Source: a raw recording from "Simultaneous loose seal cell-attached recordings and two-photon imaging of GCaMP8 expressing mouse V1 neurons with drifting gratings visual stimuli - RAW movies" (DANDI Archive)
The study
The authors express calcium sensors by AAV (synapsin promoter) in layer 2/3 neurons of mouse primary visual cortex and combine two-photon imaging with loose-seal recording of one neuron's action potentials, to test how quickly and reliably fluorescence reports firing.

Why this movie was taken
It is one of many recordings in a sensor-testing collection, not chosen for its content. Lightly anaesthetized mouse 472180, about 109 µm deep; jGCaMP8m brightens as calcium rises. Top: fluorescence, fixed contrast. Bottom: dF/F of the same field against each pixel's 25th percentile in the clip, -13.3% (black) to +62.9% (white). The recorded putative pyramidal neuron lies about 40% from the left and 65% from the top of each panel; its pipette registered one action potential, at 3.3 s. Gratings (1 Hz): 225° 1.8-3.8 s, 315° 5.8-7.8, 315° 9.8-11.8, 360° 13.8-15.8, 45° 17.8-19.8, 315° 21.8-23.8, 135° 25.8-27.8, 180° 29.8-31.8 s. Clip 0-32.8 s, 201 frames, each averaging 20 raw frames (122 Hz; about 0.16 s), so faster kinetics are blurred. Pixel 0.42 µm. No motion or bleaching correction: movement can mimic dF/F changes.

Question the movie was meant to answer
Does fluorescence in cell bodies and neuropil change during the clip, where and when, and how does it relate to the gratings and the recorded spike?

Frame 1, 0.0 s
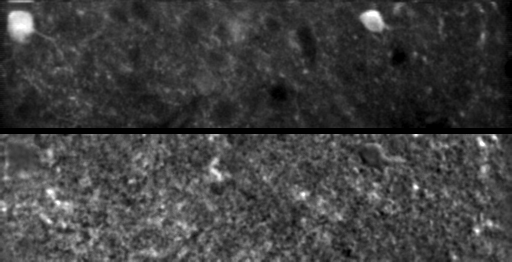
Layer 2/3 of visual cortex is a dense mesh of pyramidal cells, interneurons, dendrites and axons. When a neuron spikes, voltage-gated channels admit calcium, which jGCaMP8m binds and brightens; in neuropil, synaptic input and passing axonal spikes can also raise calcium. The gratings test which elements prefer which orientation or direction, while the pipette gives the true spikes of one cell. That cell fires only once, at 3.3 s, so this clip mainly tests single-spike detection and the activity of its surroundings.

The neuropil starts about 11% above its baseline although no grating is on. The clip is cut from a continuing recording with a grating every 4 s, so this is probably the tail of a response to a grating that ended just before the clip, rather than spontaneous activity. The recorded neuron is a faint disc barely above the neuropil, consistent with low resting calcium and modest sensor expression. Two somata with thin processes are far brighter, yet their interiors sit near baseline in dF/F, so they probably hold more sensor or more resting calcium rather than firing now. Dark round and elongated gaps are probably vessels or unlabelled cells. Short beaded segments and puncta in the neuropil, notably below the left bright soma, stand above their baseline, suggesting local calcium in dendrites or axons. The pale rim and process of the right bright soma, around a dark interior, could instead reflect slight tissue movement.

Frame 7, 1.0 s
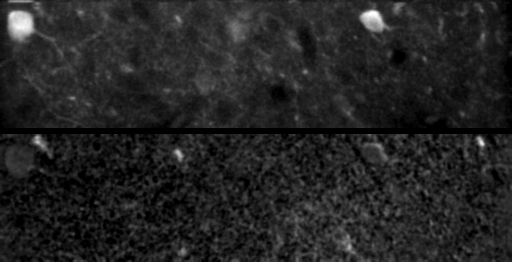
The neuropil falls from a shared elevated state into a quiet one before any grating appears. Its mean dF/F drops from about 11% to 3% between 0.0 and 0.2 s and reaches about -5% by 0.8 s, with much of the left half below baseline. Summed axonal and dendritic calcium would decay like this when firing and input stop, probably after a grating that ended just before the clip; a population burst could do the same. The recording was already running, so a scan-onset effect is unlikely.

Against this quiet background, individual neurites still fire or receive input on their own. The beaded segments below the left bright soma fade within about 0.3 s, while other short segments brighten at different times: one peaks near 0.5 s and is gone by 0.8 s, and another stays bright from 0.8 to 1.0 s. Their independence suggests separate axons or dendrites. The left soma now stands out mainly because its surroundings dimmed. The right soma's rim comes and goes, favouring tissue movement. The recorded neuron shows no clear transient, matching its silent pipette.

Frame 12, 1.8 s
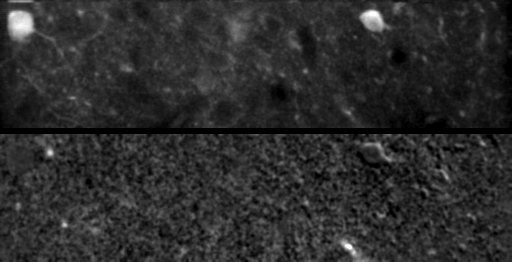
The neuropil stays in a trough and then recovers spontaneously. Its mean dF/F holds at about -4 to -5% from 0.8 to 1.3 s, deepest in the left half, then rises through 1.5 and 1.6 s to about +1% at 1.8 s. Because the rise begins before the 225° grating, the grating cannot have started it. A slow swing in population firing and synaptic drive, common under light anaesthesia, is a plausible cause, though a focus drift could also do this.

Individual neurites keep their own timing. Beside the left bright soma, a small spot, probably a bouton or spine, lights at 1.5 s, weakens at 1.6 s and brightens again at 1.8 s. A process toward the lower right brightens at 1.1 s, fades, and is stronger by 1.8 s, suggesting repeated input or spikes. The right soma's edge brightens without its interior, which still favours movement. The recorded neuron stays flat, matching its silent pipette.

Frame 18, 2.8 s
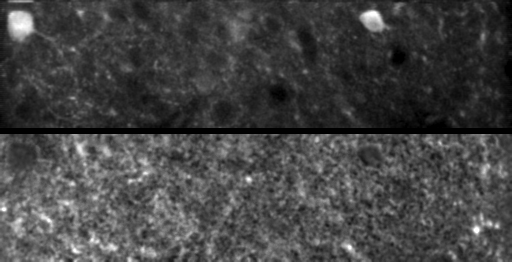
The neuropil now enters a broad activation that builds through the first second of the 225° grating. Its dF/F edges up at 2.0-2.1 s, strengthens from 2.3 s, most in the left half, and is high at 2.6-2.8 s. Summed calcium in visually driven axons and dendrites would build like this, but the rise had begun before onset, so a spontaneous upswing may contribute; one presentation cannot separate them.

Particular neurites join together: a branched cluster of puncta near the right edge and a beaded segment right of the left bright soma both light at 2.3 s and remain visible at 2.8 s, probably boutons or dendritic stretches with repeated input or spikes. The spot beside that soma is gone by 2.0 s.

Both bright somata stay near baseline, giving no sign of strong firing. The recorded neuron, still silent, appears as a darker patch within the raised neuropil at 2.6 s, so the surrounding rise does not require its spikes.

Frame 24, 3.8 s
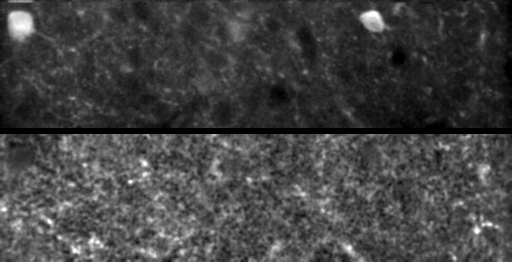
The recorded neuron fires its only spike at 3.3 s, and its soma answers with a small calcium transient. Compared with what the surrounding neuropil predicts, its fluorescence rises by about 10% in the 0.16 s sample starting at 3.4 s, is about 4% up in the next and is near baseline by 3.9 s. The brightening fills the faint disc, stands some seven times above the soma's usual scatter and is the largest such event in the clip. One action potential opening voltage-gated channels would admit a brief calcium pulse of this kind. In the dF/F view the rise hides within the raised, flickering neuropil, and averaging must have flattened its true peak and onset.

Other elements are active while the grating continues. Above the recorded neuron, a curved process lights from 3.0 s, is strongest at 3.1-3.6 s and fades by 3.8 s. It starts before the spike, so that spike did not cause it; it is probably another cell's dendrite or axon. The beaded segment right of the left bright soma and the right-edge cluster stay lit, suggesting sustained or repeated input or firing, while two spots last only about one frame.

The neuropil eases at 3.1-3.3 s and rises again by 3.6 s. One such swing cannot establish locking to the 1 Hz grating.

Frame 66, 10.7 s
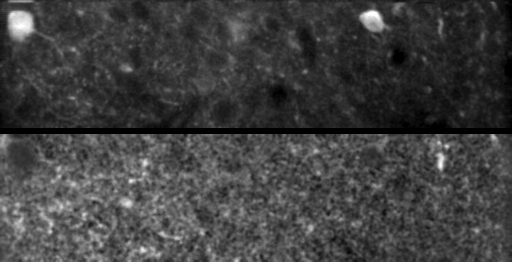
The neuropil now rises and falls with the gratings more clearly than before. After the 225° grating its dF/F dips at 4.1 s, rebounds to about 10% at 4.4 s and then ebbs, reaching its low only at 5.7 s. It climbs within about 0.4 s of the 315° onset, is still high at 7.9 s, and after smaller swings is lowest at 9.2-9.7 s before recovering by 10.2 s, after the next 315° onset at 9.8 s. Unlike the first rise, neither of these visibly precedes its grating, which supports visual drive.

A soma near the right edge, almost invisible at rest, fires strongly in the gap. It brightens from 5.1 s, exceeds 50% dF/F at 5.2 s and fades by about 5.7 s. A ring of sensor around a darker centre appears in fluorescence, as expected of cytoplasmic jGCaMP8m excluded from the nucleus, so this is probably a burst of spikes. The left bright soma stays near baseline; the right one rises about 13% at 6.2 s, from modest firing or a focus shift.

The beaded segment right of the left bright soma is lit with 225° and both 315° gratings and fades between them, so it shows no obvious preference between these orthogonal orientations. A small oval body lights repeatedly in the gaps, and processes near the left soma at 8.9 s, probably from spontaneous spikes or input. The recorded neuron shows no distinct transient, consistent with its silent pipette.

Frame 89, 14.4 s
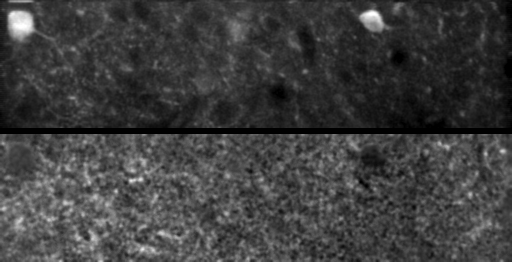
The neuropil completes another grating-linked cycle, strengthening the case for visual drive. It stays raised through the 315° grating and just past its end at 12.0 s, drops sharply by 12.5 s and is still low at 13.8 s, when the 360° grating begins. By 14.4 s it is high again, most strongly in the left half. Pooled axonal and dendritic calcium, cleared once evoked firing and input stop, would explain this. A spontaneous swing would have to match the grating timing by chance.

The beaded segment right of the left bright soma stays lit to 12.0 s, vanishes in the gap and returns with 360°, so it is probably broadly tuned or shares the population's drive. Around offset, a process and a soma-sized patch near the recorded neuron light briefly. In the gap, isolated neurites beside the left soma and a small central body brighten, probably from spontaneous spikes or input.

The recorded neuron shows no distinct transient, consistent with its silent pipette.

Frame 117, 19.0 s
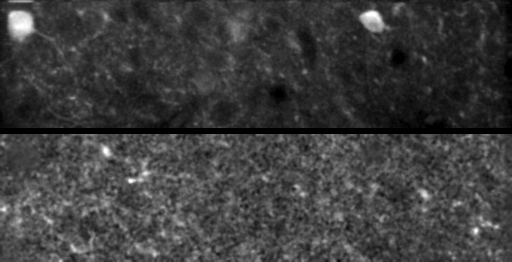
The neuropil completes a third clear grating-linked cycle, and its decline has two stages. Its dF/F stays at 10-14% through 360°, highest at about 15.4 s, and is still 11% at 15.9 s. It then drops to zero by 16.2 s, rebounds to about 6% at 16.7 s and sinks to its low at 17.5-17.9 s before recovering from 18.0 s, after 45° onset. Sensor decay could not produce a rebound, so firing or synaptic input probably resumed briefly after the grating ended before the network fell quiet. The 45° response looks a little weaker at 19.0 s, but one presentation cannot establish tuning.

A soma near the right edge brightens by about 25% at 16.9 s, together with the process beside it, so it fires during the rebound and not with the grating. A faint, diffuse soma up and to the right of the recorded neuron brightens at 14.9 s and again more weakly at 15.9 s. A small body below the beaded segment lights at 15.9 s and once more at 16.6 s. From 17.0 to 18.0 s a process beside the left bright soma lights strongly, probably spontaneously, while both bright somata hold near baseline. The beaded segment returns with 45°, supporting broad tuning or shared drive; the right-edge cluster also lights. The recorded neuron shows no distinct transient.

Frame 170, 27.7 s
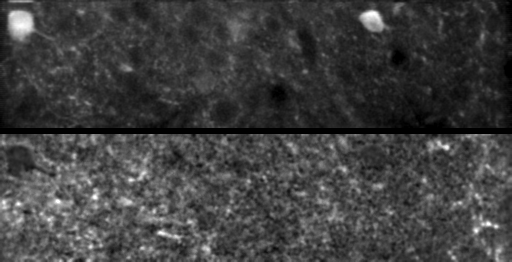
The neuropil is strongly active again during the 135° grating, and its sharp rise is the best evidence yet for visual drive. After 45° ended, its dF/F dipped at 20.0 s, rebounded to about 9% at 20.3-20.5 s, as high as during that grating, and fell to its low at 21.0-21.3 s. It had already climbed back to about zero when 315° began at 21.8 s, so slow recovery overlaps that onset. After 315° it falls abruptly between 23.9 and 24.3 s with little rebound and reaches a low at 25.3 s. At 25.9 s it is near zero, then jumps to 8% at 26.1 s and stays near 10% through 27.7 s. Many axons and dendrites probably load with calcium together as visual input recruits them. The larger rise in the left half is partly exaggerated because dF/F is damped in dimmer tissue.

The beaded segment follows this cycle and responds again to 135°, supporting broad tuning or shared drive. The right-edge cluster and a thin process below and left of the recorded neuron also stay lit. A process near the right edge brightens both in the gap and during gratings, so it keeps its own timing.

The left bright soma and its process look darker at 27.7 s beside a pale rim, suggesting slight movement or focus drift rather than a calcium drop. The recorded neuron shows no distinct transient.

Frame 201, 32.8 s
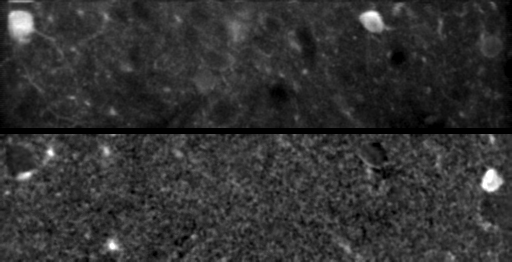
The neuropil completes a last grating-linked cycle. It is quiet at 28.9-29.5 s and only slightly raised at 30.0 s, just after 180° onset, then holds at 11-13% from 30.3 to 31.8 s. It drops to about 3% at 32.1 s, surges back to 10% for one frame at 32.5 s and falls again. The beaded segment follows it. The probable vessel lumens barely brighten with the grating, so stray screen light cannot explain the neuropil's rise; calcium in recruited axons and dendrites can.

A soma near the right edge again becomes active around this grating rather than with it. It brightens by about 30% at 28.5 s and again at 29.5 s, subsides slowly as 180° plays, then jumps at 32.5 s, during the surge, and exceeds 55% by 32.8 s, when it becomes visible in fluorescence too. This soma-filling signal probably reflects bursts of spikes, perhaps driven by grating offset or released from suppression. Compact spots near the left bright soma also light in both gaps, perhaps from spontaneous spikes or the same release. The crescent along that soma's edge lights briefly without matching the tissue's small shifts, so it is more likely an adjoining neurite than movement.

The recorded neuron shows no distinct transient.

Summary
Visual input recruits many layer 2/3 axons and dendrites together, and jGCaMP8m reports their pooled calcium as a field-wide neuropil signal. Mean dF/F rises from about -5 to +2% before a grating to 9-14% during it, reaching half its rise about 0.2-0.4 s after onset, for all eight gratings. Between them lie troughs near 0.8-1.3, 5.7, 9.2-9.7, 12.6-13.8, 17.7, 21.2, 25.3 and 29 s. After offset the signal falls within about 0.5 s, often rebounds at 0.6-1.0 s, and then reaches its deepest low, a sequence that sensor decay alone cannot produce.

Individual neurites follow the population or keep their own timing: a beaded segment joins every grating, while spots beside the left bright soma light mostly in the gaps. The two bright somata stay mostly near baseline, apart from edge signals that suggest movement and one rise of about 13% in the right one at 6.2 s. A soma near the right edge fires strongly between gratings. The recorded neuron shows one clear transient, right after its only spike.

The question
The movie answers it largely. Neuropil fluorescence changes with every grating. In-plane tissue shifts stay near or below half a pixel (about 0.2 µm) and a probable vessel lumen barely brightens, so neither lateral motion nor stray screen light explains it. Visual drive is well supported, although recovery began before the 225° grating at 1.8 s and the 315° grating at 21.8 s, so slow spontaneous swings add to it. Other work in mouse layer 2/3 also found neuropil responses to gratings more reliable than those of cells [PMC5519560]. Direction tuning cannot be judged, because most directions appear once; repeats of 315° gave 10-12%, much of the range across directions.

The single spike at 3.3 s is visible: after allowing for neuropil, the recorded soma brightens by about 10% at 3.4-3.6 s and is near baseline by 3.9 s. This is the largest such event in its trace, about seven times the scatter, though 0.16 s averaging hides its true peak and speed. The spike fell within the 225° grating, but one spike cannot show that the grating caused it.

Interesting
1. The right-edge soma is active only around the gaps: at about 5.2, 16.9, 28.5, 29.5 and 32.5-32.8 s, by 25-57%. I am confident of these calcium rises, but not of their cause. It may respond to offset, fire spontaneously, or be suppressed by gratings, as many VIP interneurons are at high contrast [PMC7591255]. Repeated gratings with varied gaps, recording from that cell and labelling its type, would separate these.

2. The neuropil's rebound after offset is 5.6-7.0% after 225°, 360°, 45° and 180°, but 0-2% after all three 315° gratings and 135°, which share one orientation. Delayed reactivation after brief grating flashes, with orientation selectivity, is known in awake mouse V1 [PMC4537103]. Confidence is moderate for the rebound and low for its link to orientation, noticed afterwards in eight trials. Many randomized repeats would test it.

3. The neuropil stays raised through each grating with at most about 1% of ripple at 1 Hz, no clearer than at neighbouring frequencies. Pooling neurites with different phases, or phase-insensitive input, could produce this. The two brightest somata may likewise hide activity: they could be silent, or filled with sensor; nucleus-filled GCaMP neurons respond poorly [PMC9699699]. Confidence is low for both mechanisms. Comparing single boutons with pooled neuropil, and evoking spikes with a nuclear marker, would test them.

